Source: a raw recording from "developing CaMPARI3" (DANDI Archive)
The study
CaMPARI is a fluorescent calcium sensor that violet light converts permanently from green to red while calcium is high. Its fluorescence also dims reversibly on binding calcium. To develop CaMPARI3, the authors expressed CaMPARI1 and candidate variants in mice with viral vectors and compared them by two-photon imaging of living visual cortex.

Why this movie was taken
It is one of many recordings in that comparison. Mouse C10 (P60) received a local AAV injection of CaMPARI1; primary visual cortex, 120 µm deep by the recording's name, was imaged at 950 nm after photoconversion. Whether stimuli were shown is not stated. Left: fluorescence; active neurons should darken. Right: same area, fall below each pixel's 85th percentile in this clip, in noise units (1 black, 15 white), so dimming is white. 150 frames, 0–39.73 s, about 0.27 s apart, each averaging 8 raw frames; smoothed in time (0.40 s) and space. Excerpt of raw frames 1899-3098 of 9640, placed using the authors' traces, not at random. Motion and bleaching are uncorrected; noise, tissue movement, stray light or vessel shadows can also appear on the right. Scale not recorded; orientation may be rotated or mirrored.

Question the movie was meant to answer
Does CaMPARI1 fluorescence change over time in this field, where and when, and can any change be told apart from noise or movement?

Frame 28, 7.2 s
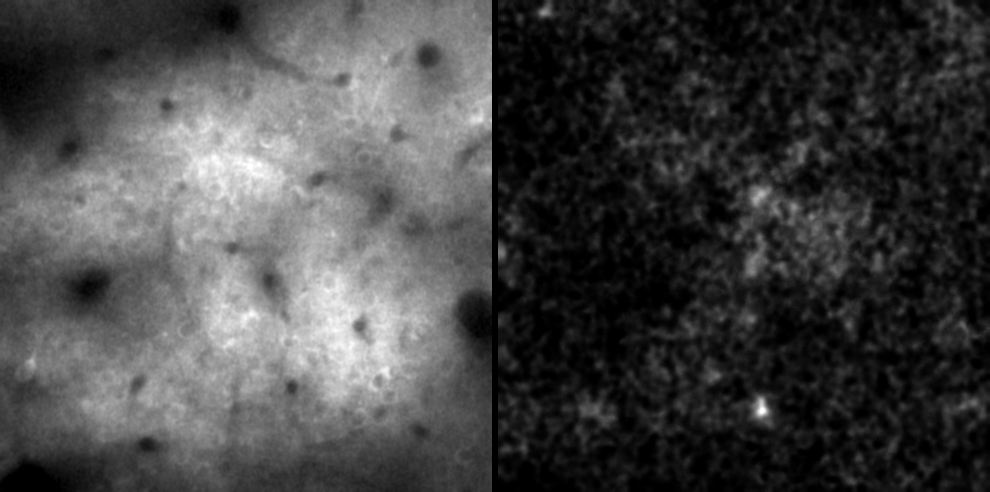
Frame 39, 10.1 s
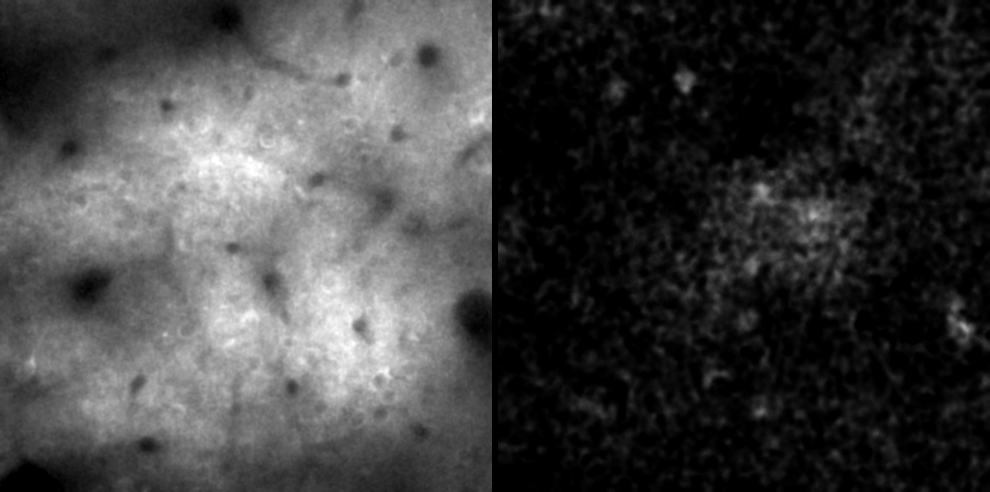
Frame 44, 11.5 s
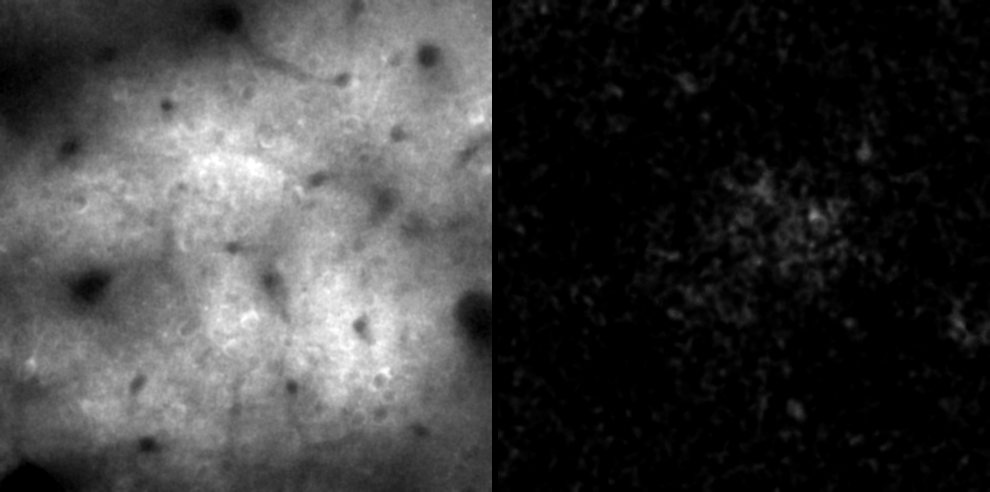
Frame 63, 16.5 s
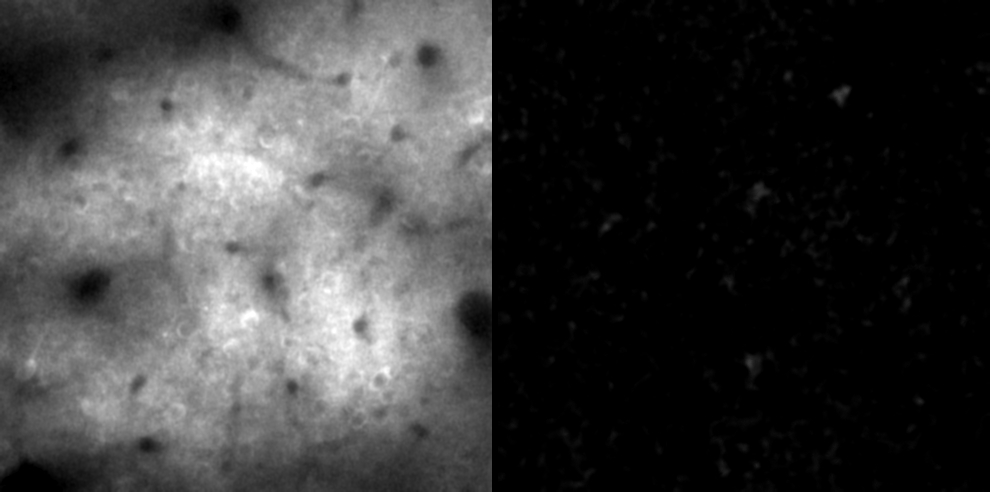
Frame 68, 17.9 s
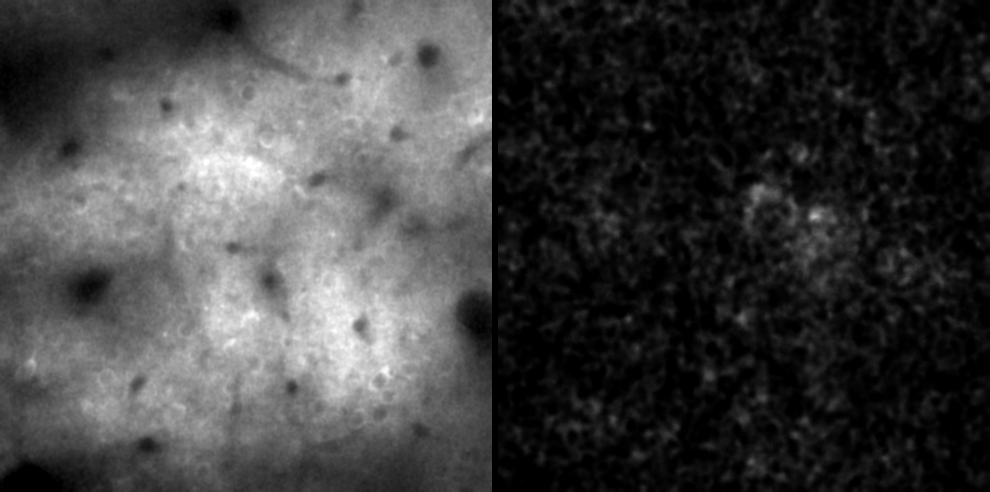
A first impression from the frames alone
Episodes one and two recruit largely the same sources, episode three a different set. Seen by eye: several sites active at 7-11 s reappear at 18-24 s: the two main patch foci, the ring-shaped cell far from the patch, the crescent-shaped source just beyond the patch (visible at 7.7-10.1 s and again at 18.7-23.7 s), and the small elongated source (7.7-10.1 s and 18.4-20 s). The last two repeats are not linked in the notes. In the third episode none of these is prominent, and the strongest sources are new (29.3-34 s). Yet the patch neuropil dims in all three. Established: V1 neurons are often tuned to orientation and direction. Inference: stimuli one and two may have been alike in orientation and stimulus three different, which would give CaMPARI1 dimming usable cell-level tuning. The broad patch then looks like a less selective component, either pooled neuropil or blood.

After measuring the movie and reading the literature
Two dimming bouts share cells; a third differs
In one 40-second recording of mouse visual cortex, a calcium sensor that darkens in active neurons showed three bouts of dimming about 12 seconds apart; about a third of the small spots found in the first or second bout also dimmed in the other, but few did so in the third, and the stimulus list needed to explain this is missing.

Whether bouts one and two had similar stimuli cannot be tested: there is no stimulus list and each bout occurs once.

Neurons carrying CaMPARI1 darken when calcium rises. This clip darkens three times, about 12 s apart. The first reader proposed that the first two bouts used largely the same sources and the third a different set.

Part of that is seen. Four of the five named sites, two foci in the patch, a ring cell and an elongated source, dim in bouts one and two and barely in three, while three other sites dim only in three. This survives three choices of baseline. When sources are chosen in one bout and read in another, 7 of 21 repeat between one and two, against 4 of 23 and 2 of 24 for pairs with three. By count this is borderline (p 0.03-0.14 over settings); by strength it is firmer (p below 0.002), though some sources are counted twice. Spots that brighten relative to their surround repeat similarly in every pair.

Much speaks against the stronger wording. Fourteen of 21 sources did not repeat. Whole-map similarity favours bouts one and two with the baseline taken before each bout or as the clip median, but not after it, when two and three are as alike. A shuffle test on sources picked by overall peak found nothing. The fifth site, a crescent, sits on a vessel-shadow rim and gives opposite answers by two measures. The patch does dim in all three bouts, but whether it is less selective is open.

Other clips give limited support. The same pairing is clear in none of five, suggestive in 326; in 364 a different pair shares many sources (20 of 29), noticed afterwards. The 12 s rhythm is better supported: in six clips it has a similar phase in raw-frame count (p 0.0006), which placing the excerpts on a dip would not create. I infer stimulus pacing at about 85%. A published protocol allows 4 s gratings plus 8 s grey, though its 40 trials would not fit in 9,640 frames, and one clip, 369, is irregular.

The cause of the change in sources is untested. Tuning plus trial variability is my leading account (about 50%), then variability alone (30%) and drift (15%). Averaging and smoothing cannot move spots between bouts; blood may contribute to the broad dimming (PMC12119086).

Stimulus-selective dimming of CaMPARI1 in V1 is already published with labelled repeats (PMC9871923). What remains is one clip in which a change of sources shows by eye: an illustration, not a discovery.

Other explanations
(a) Single-trial variability of sparse cells without stimulus difference, about 30%. For: most sources do not repeat; one site fires between bouts. Against: four repeaters vanish together; three bout-3 sites near zero before.
(b) Drift in brain state or baseline, nearer bouts more alike, about 15%. For: the mean of adjacent pairs exceeds 1-3 in 6 of 6 clips, and whole-map pairing changes with baseline. Against: source-level pattern survives three baselines; 2-3 shares no more sources than 1-3 here.
(c) Vessel dilation, blood or axial movement, about 4% for the sources; plausible for the broad dimming and crescent. GFP alone dims at grating onset in V1 (PMC12119086). Vessel-shadow area rises only 1-7%, comparing peak with mean, so not decisive. Axial movement untestable.
(d) Display, averaging or excerpting, about 1% for the change itself. Eight-frame averaging and 0.40 s smoothing cannot move a spot between bouts 12 s apart; sites reproduce from the left panel under three baselines. Clip-wide 85th-percentile baseline does affect slow levels such as the crescent. Excerpting around the clearest dip means three bouts were not a random sample.

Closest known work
PMC9871923 (passages opened) is nearest: CaMPARI1 dimming in mouse V1, 950 nm, 30 frames/s, 4 s gratings in 8 directions, 4 or 8 s grey, 5 repeats; 12.5% of cells 'tuned', 8.6% 'oriented'. Same sensor, area and readout. Different: labelled repeats and statistics there; three unlabelled bouts after photoconversion here. Left as new: only that a change of sources between bouts is visible by eye in single unlabelled trials, a weaker version of the published result.
PMC6202339 (passages opened): CaMPARI2 in V1, eight directions recorded after photoconversion, orientation-selective cells; other sensor version.
PMC5519560 (passages opened): V1 neuropil responses more reliable than somata, and neuropil populations discriminate perpendicular gratings; other indicators.
PMC12119086 (passages opened): GFP dims to gratings through blood-related occlusion.
PMC7018721 (abstract only): sparse, variable V1 populations.

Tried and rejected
Clip-peak selection: 155 candidates, noise-dominated; stricter, 22, but choosing each source on its own maximum forces negative correlations, so replaced by one-bout-out selection. Withdrawn from my first draft: that whole maps show the pairing robustly; that the crescent is simply a bout-3 source; that one alike pair is clear in two other clips (only 364); that the patch is shown to be selective (baseline not tested). Cycle number modulo 8 could not identify direction: order unknown.

